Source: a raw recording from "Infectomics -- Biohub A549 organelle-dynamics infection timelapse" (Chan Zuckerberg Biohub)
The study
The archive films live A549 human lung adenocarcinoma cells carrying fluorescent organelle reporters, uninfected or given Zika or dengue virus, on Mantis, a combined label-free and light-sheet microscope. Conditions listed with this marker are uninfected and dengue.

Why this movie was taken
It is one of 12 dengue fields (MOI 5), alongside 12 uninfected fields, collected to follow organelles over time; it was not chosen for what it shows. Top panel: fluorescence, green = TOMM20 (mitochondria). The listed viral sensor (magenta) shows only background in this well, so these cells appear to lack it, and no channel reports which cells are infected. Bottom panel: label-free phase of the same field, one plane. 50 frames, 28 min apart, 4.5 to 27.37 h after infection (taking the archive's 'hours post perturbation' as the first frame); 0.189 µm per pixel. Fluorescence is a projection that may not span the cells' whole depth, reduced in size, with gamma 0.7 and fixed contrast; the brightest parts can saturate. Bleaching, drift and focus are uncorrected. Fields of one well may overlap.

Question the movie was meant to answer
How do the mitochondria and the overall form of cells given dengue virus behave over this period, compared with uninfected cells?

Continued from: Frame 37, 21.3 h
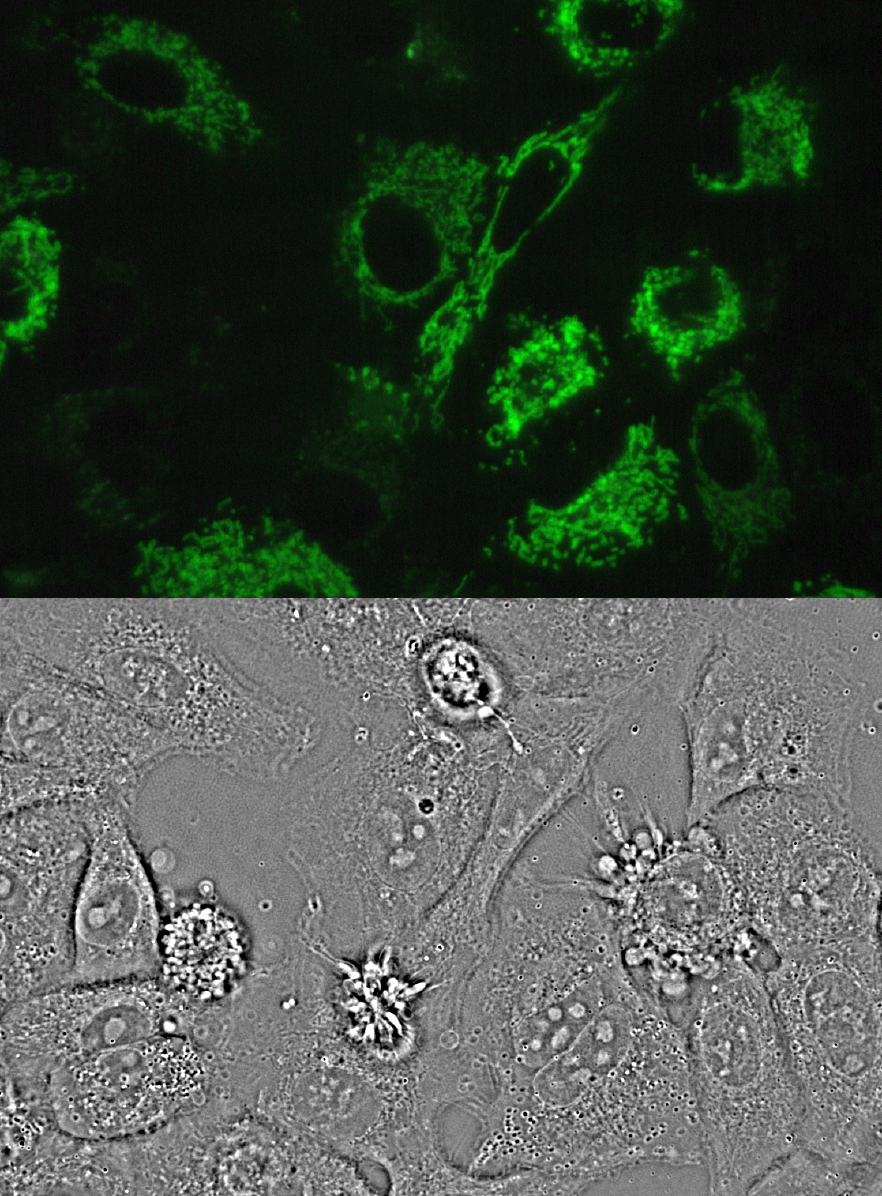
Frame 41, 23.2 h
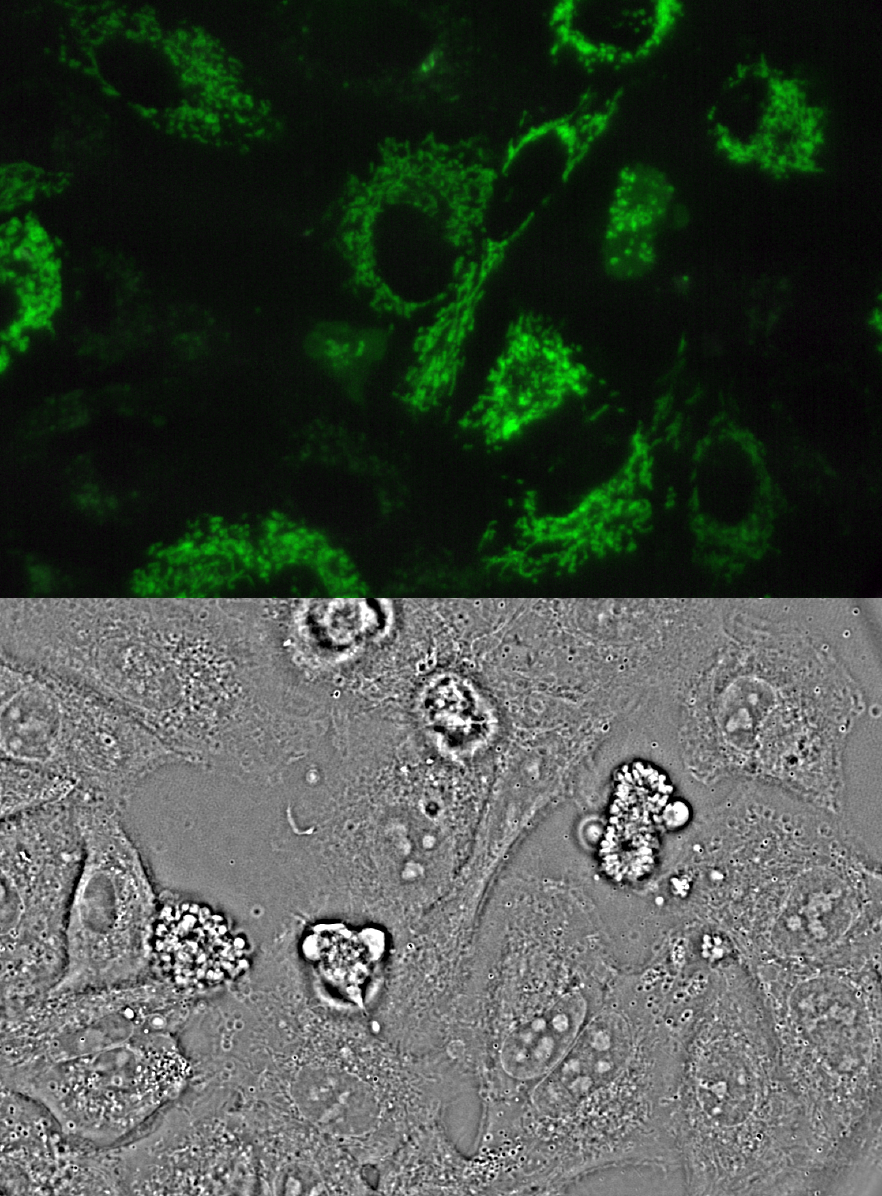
The contracting labelled daughter dies rather than recovers, supporting apoptosis. By 21.8 h it is a cluster of blebs and its ring has collapsed into puncta; from 22.2 h the remaining puncta sit in a TOMM20 haze that fills the body and extends into blebs. The ring layout outlasted the first contraction, but its pieces were already shorter by then, so frames 28 minutes apart cannot say whether fragmentation or contraction came first. The haze could be reporter released from damaged membranes, though thickness and autofluorescence may add to it. The older spiky remains round up with swollen blebs and a similar haze, perhaps through late loss of membrane integrity.

The lower of the first division's pressed daughters draws its mass upward into an arm of aligned tubules beside the vacated area, probably as microtubules follow cell spreading. Its refractile granules gather into clusters toward the two ends of the cell. Longer mitochondria there argue against lasting stress fragmentation, although the upper sister's mass stays compact. The stretched daughter's flank strand breaks into pieces again. Another cell is rounded at the upper edge by 22.7 h, its fate unclear. Nothing identifies dengue as the cause.

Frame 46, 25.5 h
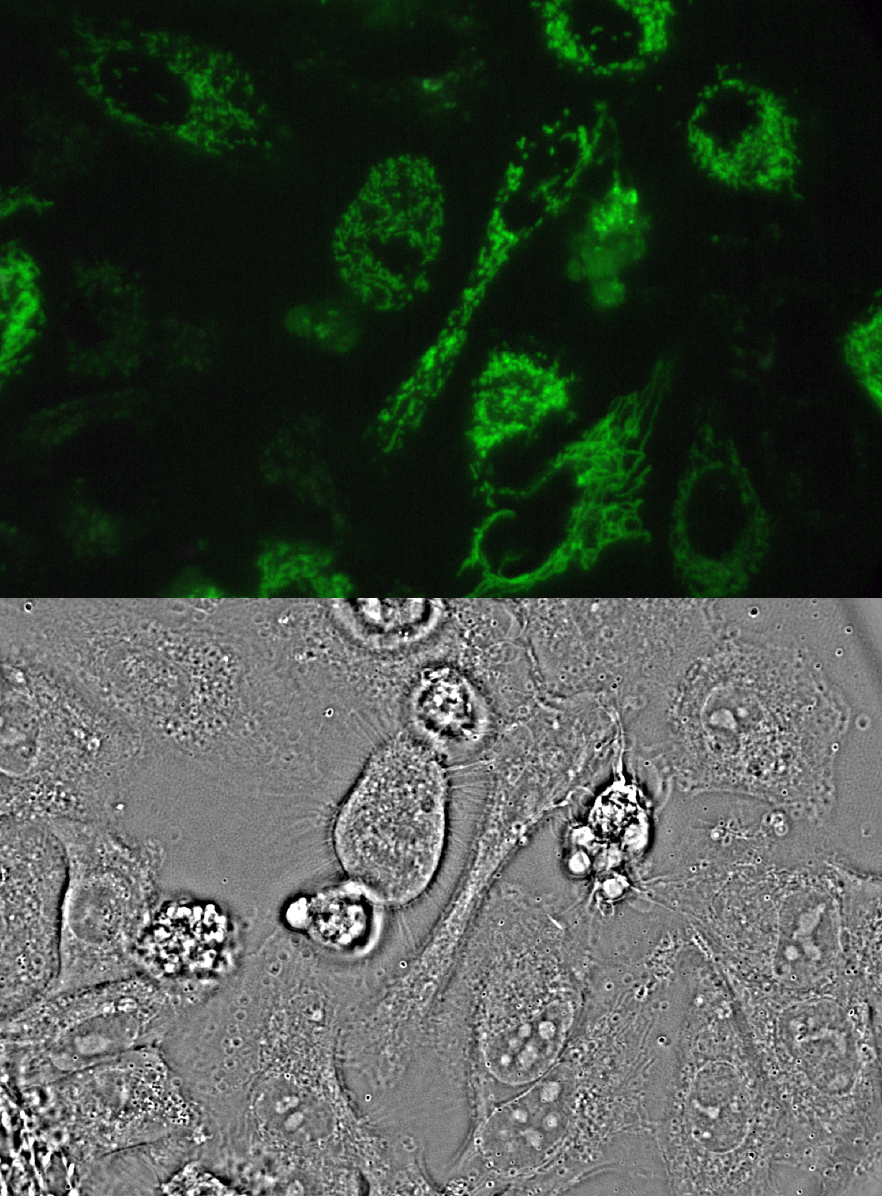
The ring-shaped cell beside the stretched daughter, probably the survivor of the paired interphase cells, appears to enter mitosis. It is flat around an open nuclear space at 25.0 h, with nucleoli already fading. By 25.5 h it is a smooth-edged oval held by radiating retraction fibres, its nucleus no longer distinct by phase and short mitochondria lying across much of the former nuclear area. Nuclear envelope breakdown and CDK1-driven fission would explain this, and the absence of blebs argues against death.

The first division's daughters now part visibly. In the lower one, the mitochondria become long, branched tubules encircling the nucleus, while the upper one's mass stays compact. These differing networks, and a clear dark border between the nuclei, identify two apposed cells, though a beaded chain still runs along the border. The stretched daughter lengthens and spaces separate rods along its axis.

Blebbing bodies appear at two margins of the field by 24.1 h, as part of a labelled network is lost there; death is likely, but both are partly out of view. Nothing ties these changes to dengue.

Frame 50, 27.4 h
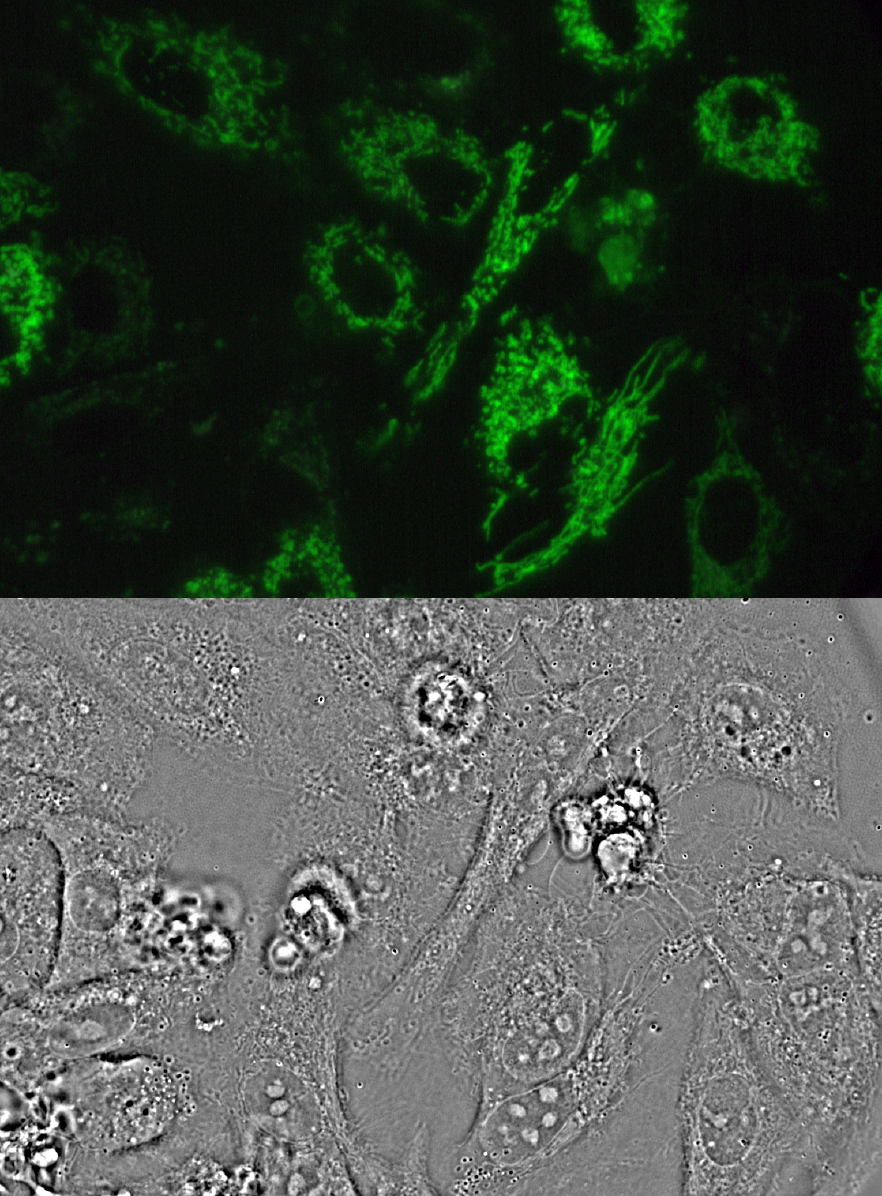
The ring-shaped cell was in mitosis, as its daughters now show. By 26.0 h they touch only at a narrow point and have open nuclear spaces, so chromosome segregation and furrowing took at most about half an hour. The lower daughter spreads first; by 26.4 h both are flat. The lower keeps a mitochondrial ring, while the upper gathers most of its network on one nuclear side, probably around its centrosome.

The pressed pair now diverges clearly. The upper cell's compact mass loosens into short rods, whereas the lower cell's branched network pulls into long, nearly parallel tubules along its outer flank, probably following microtubules. The beaded chain between them breaks up by 26.4 h. These contrasts strengthen the two-cell reading, and sharp tubules next door argue against defocus as the cause of the short forms.

The stretched daughter draws mitochondria back from its tail, leaving an isolated group. Fission, fusion and division thus continue to 27.4 h beside scattered deaths; without an infection marker or the uninfected fields, none can be credited to dengue.

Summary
These A549 cells keep remodelling their mitochondria as they divide, spread and sometimes die. Fission, fusion and microtubule transport probably set network shape, while actomyosin and adhesion set cell shape. Labelled divisions occur around 7.3–7.8, 11.0–11.5, 16.6–17.1 and 25.5–26.0 h, with probable ones partly out of view at 11.5 and 16.6 h. In the four seen whole, cells round up, mitochondria appear as short rods, both daughters inherit them, and the daughters usually respread within an hour. Network recovery varies: the second division regained long tubules quickly, the first stayed compact for hours, its two daughters remaining pressed nucleus to nucleus until a clear border appeared late.

Deaths begin by 9.6 h and recur from 13.8 h, with contraction and blebbing that suggest apoptosis. Some compact or spiky cells recovered while a flat neighbour died, so shape alone did not predict fate. Sisters also diverged: of the second division's daughters, one died at 21.3–21.8 h and the other stretched and lived; of the paired interphase cells, one died at 18.5 h and the other divided at 25.5 h.

By 27.4 h, short-rod, ring-shaped and long parallel networks coexist.

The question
This movie answers it partly: it describes dengue-exposed cells but carries no infection marker. Most labelled living cells keep recognisable networks from 4.5 to 27.4 h, with no uniform elongation, fragmentation or perinuclear collapse. The 10.6, 16.2 and 19.9 h frames show this, and 27.4 h shows both short and long forms. Two uninfected fields of the archive likewise show perinuclear networks, and one shows short rods in rounded dividing cells at 7.3 h, so the mitotic shortening needs no virus.

Dead bodies accumulate here: about six cells within the field by 21.8 h, plus two at its margins by 24.1 h. One uninfected field shows no clear death and the other two, at about 22 h; a second dengue field of the same well shows one. The excess here is therefore suggestive but not consistent, and with one well per condition examined, virus, light stress or local culture conditions could explain it. Matched division, death and mitochondrial-length counts across wells, with infection staining, are needed; crowding, focus and dimming of the reporter limit length measurements.

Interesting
1. Refractile granules of the first dividing cell are shared by its daughters, stay at roughly 100–140 until about 22 h while moving into clusters toward the lower daughter's ends, then fall to about half by 27 h. If they are lipid droplets, this may be consumption; dengue-induced autophagy depletes droplet triglycerides in other work (PMC3185800). Movement, focus and clusters leaving the cell body could account for part of the fall, and granules also shift and thin in uninfected cells, so the cause is a guess. Stain lipids and viral antigen, with and without autophagy or lipase inhibition, in both conditions.

2. Those pressed sisters share surroundings but end with short rods in the upper and long parallel tubules in the lower (27.4 h). Cell shape, cell-cycle stage or unequal infection could explain this. I am confident of the difference and fairly confident of sisterhood, since both nuclei can be followed from the division. Track lineages with microtubule and cell-cycle reporters, then stain for NS3.

3. In the cell dying at 21.3–21.8 h, the mitochondrial ring kept its layout as the cell first contracted, but its pieces were already shorter, and only later came puncta and haze. Whether fragmentation precedes or follows collapse is unresolved from one cell at 28-minute sampling. Image faster with caspase, membrane-potential and cytochrome c reporters, with and without caspase or ROCK inhibition.

